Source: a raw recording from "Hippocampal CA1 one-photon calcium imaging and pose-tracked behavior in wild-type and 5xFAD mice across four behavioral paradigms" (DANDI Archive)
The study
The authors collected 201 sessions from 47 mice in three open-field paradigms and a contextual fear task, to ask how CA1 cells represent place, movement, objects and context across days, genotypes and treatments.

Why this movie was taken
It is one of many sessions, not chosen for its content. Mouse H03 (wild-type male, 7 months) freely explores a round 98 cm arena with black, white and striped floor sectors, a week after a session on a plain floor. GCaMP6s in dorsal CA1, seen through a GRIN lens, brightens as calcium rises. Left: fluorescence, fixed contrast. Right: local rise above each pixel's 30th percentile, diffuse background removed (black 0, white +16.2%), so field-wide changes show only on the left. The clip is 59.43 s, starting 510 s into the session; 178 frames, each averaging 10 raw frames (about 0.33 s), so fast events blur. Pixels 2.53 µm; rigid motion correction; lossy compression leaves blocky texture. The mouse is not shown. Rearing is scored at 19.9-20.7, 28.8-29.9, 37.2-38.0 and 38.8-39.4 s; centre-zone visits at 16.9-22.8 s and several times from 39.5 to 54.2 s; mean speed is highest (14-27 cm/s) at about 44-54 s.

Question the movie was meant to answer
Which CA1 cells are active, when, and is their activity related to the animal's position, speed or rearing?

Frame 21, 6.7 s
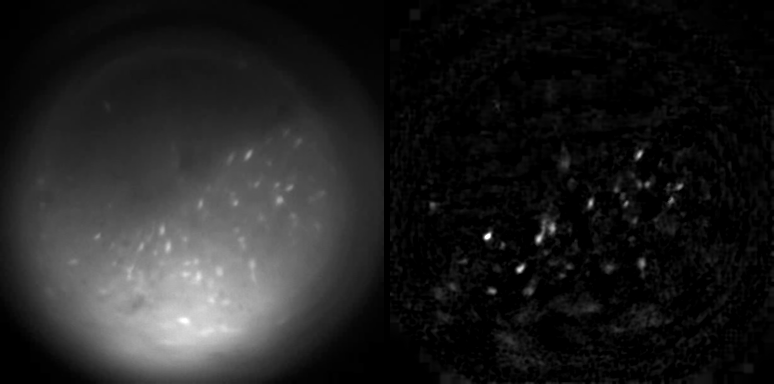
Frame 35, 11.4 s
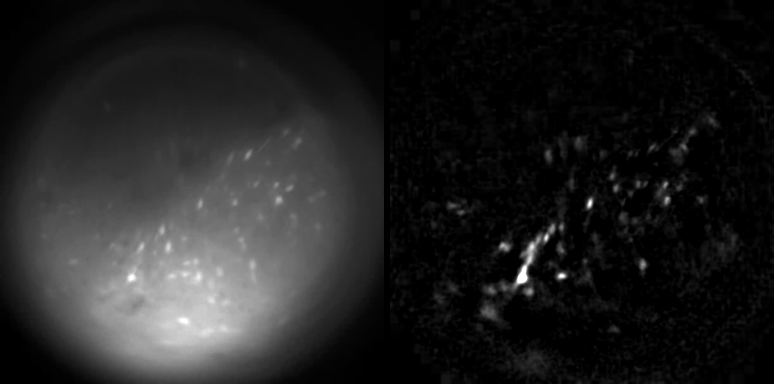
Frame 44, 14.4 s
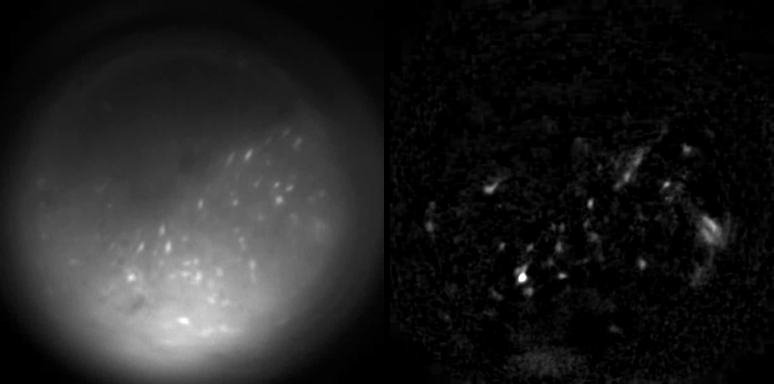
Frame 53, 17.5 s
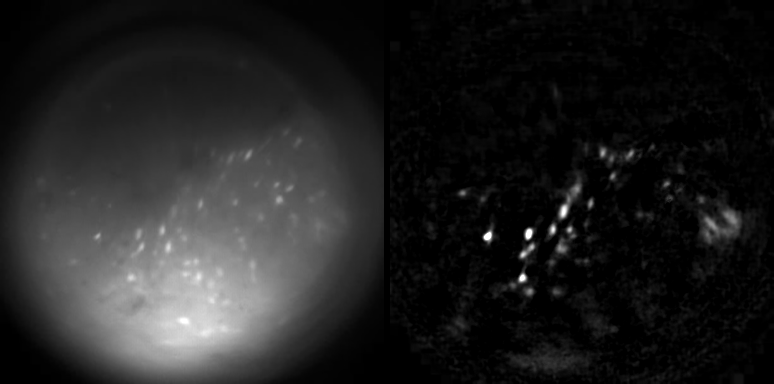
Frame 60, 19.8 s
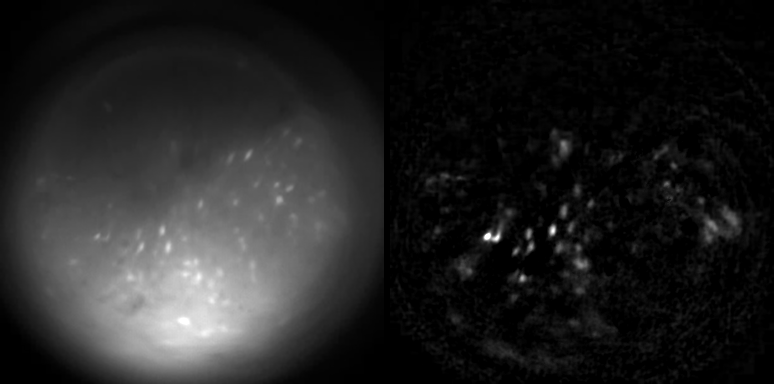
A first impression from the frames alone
A minority of cells hold a raised signal for about 14-19 s each, in overlapping succession. In the sheets the mid-band soma is visible in essentially every frame from 5.0 to 18.5 s. The band-edge soma is visible from about 16.8 to 30.6 s, the deep-band round soma from about 30.2 to 49.0 s, and the far-tip soma from about 34 to 51 s. The mid-band soma is back at the same site by 52.4-59.4 s. The notes treat these as isolated cases of 'continued firing' and do not join them. Single-burst decays here have time constants near 3 s, so 14-19 s requires repeated spiking, another calcium source or a slow optical change. The epochs partly tile the clip, which would suit a slow signal (elapsed time, broad region, behavioural episode) running beneath the brief bursts; this is inference. Interneurons, overlapping out-of-focus cells or slow focus drift across a tilted layer are alternatives.

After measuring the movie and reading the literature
Steadily bright hippocampal cells tend to change slowly
In this mouse's hippocampus four cells brighten and dim smoothly over about 15-30 seconds instead of flashing, and cells that glow all the time tend to fluctuate about twice as slowly as their neighbours, here and in a recording of the same mouse a week earlier; why is not known.

What fails first: the reader's 14-19 s fits only 2 of 4 cells, and the 'succession' is no better than chance for 10 slow cells (P=0.13). Cause could not be tested: there is no nuclear marker, cell-type label or electrical recording.

What is there: four of four cells carry slow, smooth epochs. On the unprocessed left panel they stay above half range for about 15, 32, 24 and 19 s, rising and falling almost symmetrically, whereas a typical bursting cell jumps up and decays with a time constant of 2.4 s. Three of the four are bright even at their dimmest.

That brightness matters more widely. Of 17 standing-bright sites, 15 fluctuate more slowly than the median dim site (half-width 4.0 against 2.0 s). The link survives amplitude matching, detrending, an undivided measure and leaving the four cells out. It is a tendency, not a class: only 7 of 17 reach 4.5 s, and 9 dim sites do too. Removing components shared between bright cells shrinks the gap to 2.4 against 1.7 s, so some slowness is common to many cells and its origin is unknown.

Focus drift is unlikely to be the main cause. In all four cells, simulated defocus broadens the profile, while the real dim cell stays sharp. Averaging raw frames cannot create such long epochs; the one-minute excerpt does cut some short.

In the same mouse a week earlier, 23 of 25 standing-bright sites were slower than the dim median. Sites slow in the later session were slower in the earlier one (3.7 against 2.4 s; 10 of 13 above the others' median, p=0.003). Within bright sites alone this was not significant (n=15, p=0.23), and it held among dim sites, so brightness is not the whole story. A second mouse is borderline and three could not be tested. The claim therefore rests on one animal. The opposed pairing of the four cells repeats in sign but mostly vanishes on detrending.

The likeliest cause, inferred, is indicator overexpression, perhaps nucleus-filled cells. PMC9699699, opened, reports weaker responses of such cells in vivo and widened signals in culture. What remains new is the brightness-slowness link in CA1 of a freely moving mouse. Tonically firing neurons are the chief rival. The practical message is that event detection built for fast-rising transients may mishandle these cells (inference).

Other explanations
1. Tonically active interneurons or pyramidal cells with slowly varying rate (about 30%; inference). For: CAG is not cell-type specific (established knowledge); graded, symmetric change fits. Against: 3 of 4 cells show no speed relation; mid r=-0.48, p=0.03 uncorrected for four tests. Cell identity was not tested.

2. Focus or z-drift as main cause (about 5%), or contributing (more likely). For: whole-field sharpness correlates 0.69, 0.63, -0.56, -0.60 with the four, though it contains their own light; 1 of 14 dark sites, (286,195), follows PC1 at -0.68 and others reach about 0.4-0.5; shared components carry part of the slowness. Against: in 4 of 4 cells, blurring the bright image to match the dim peak broadens the profile (edge at 3-4 px: 0.42 to 0.66) while the real dim profile stays sharp (0.38); flux within 5.5 px changes 1.7- to 5.5-fold; no planar gradient in PC1 loadings (R2 0.04, p=0.48).

3. Bleaching or linear trend (<5% for S2). The link survives detrending. In S1, though, the opposed pairs largely vanish after detrending.

4. Summed bursts or overlapping cells (about 10%). Against: no sawtooth, near-zero skew, unchanged profile in mid, edge and tip. For: the deep site's annulus catches its neighbour (131,277), and its dim profile has a raised outer ring.

5. Aberrant Ca2+ microwaves (<5%): published waves span 200-300 µm and move at 5-25 µm/s; here a bright neighbour about 50 µm from the edge cell, (168,248), changes little. No wave-tracking test was run.

6. Elapsed-time, place or episode code (about 5%): untestable with one or two cycles per cell and no position trace.

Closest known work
Nearest: PMC9699699 (passages opened). Nucleus-filled GCaMP6m neurons in vivo respond less; in culture, long GCaMP expression widens oscillation FWHM, up to about 10-fold. Same: distorted, wide signals under long or strong expression. What is left as new: the link between standing brightness and slowness in CA1 of a freely moving mouse, and its partial carry-over across a week.

PMC5904127 (passages opened): nuclear accumulation and Ca2+ dysregulation scaling with GCaMP level, in culture; no 15-30 s epochs in what I read.

PMC11265795 (passages opened): AAV-GCaMP microwaves in CA1; travelling and multi-cell.

PMC12714023 (passages opened): persistent firing in CA1 slices with carbachol, time constants 1.1-49.3 s; decays after a stimulus, in vitro.

PMC12712063 (passages opened): opposed ramp-up and ramp-down CA1 populations over seconds in a task.

PMC6428725 (not opened, abstract only): CA1 interneuron dendritic calcium across locomotion; a lead only.

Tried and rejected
Could processing produce it? Ten-frame averaging (0.33 s) cannot create 15-30 s epochs, but hides fast spiking inside them. The right panel's percentile baseline, clipping and damping distort durations there (runs to 33 s), so the left panel was used. Dividing by local background is not the cause (undivided test). Rigid registration leaves at most 0.2 px. A 60 s excerpt truncates epochs (mid and edge run into the clip end) and limits any claim about recurrence.

Failed or adverse: tiling (P=0.13); PC1 vs speed (r=-0.39, p=0.34); correlation structure over all sites; rise index across sessions. PC1 of 36 standing cells takes 32% of variance against a null 95th percentile of 28%: a shared component of unknown origin. My first cross-session comparison (4.0 vs 2.0 s, p=0.0003) recentred only the slow sites; it is replaced by the symmetric one (3.7 vs 2.4 s, p=0.003).

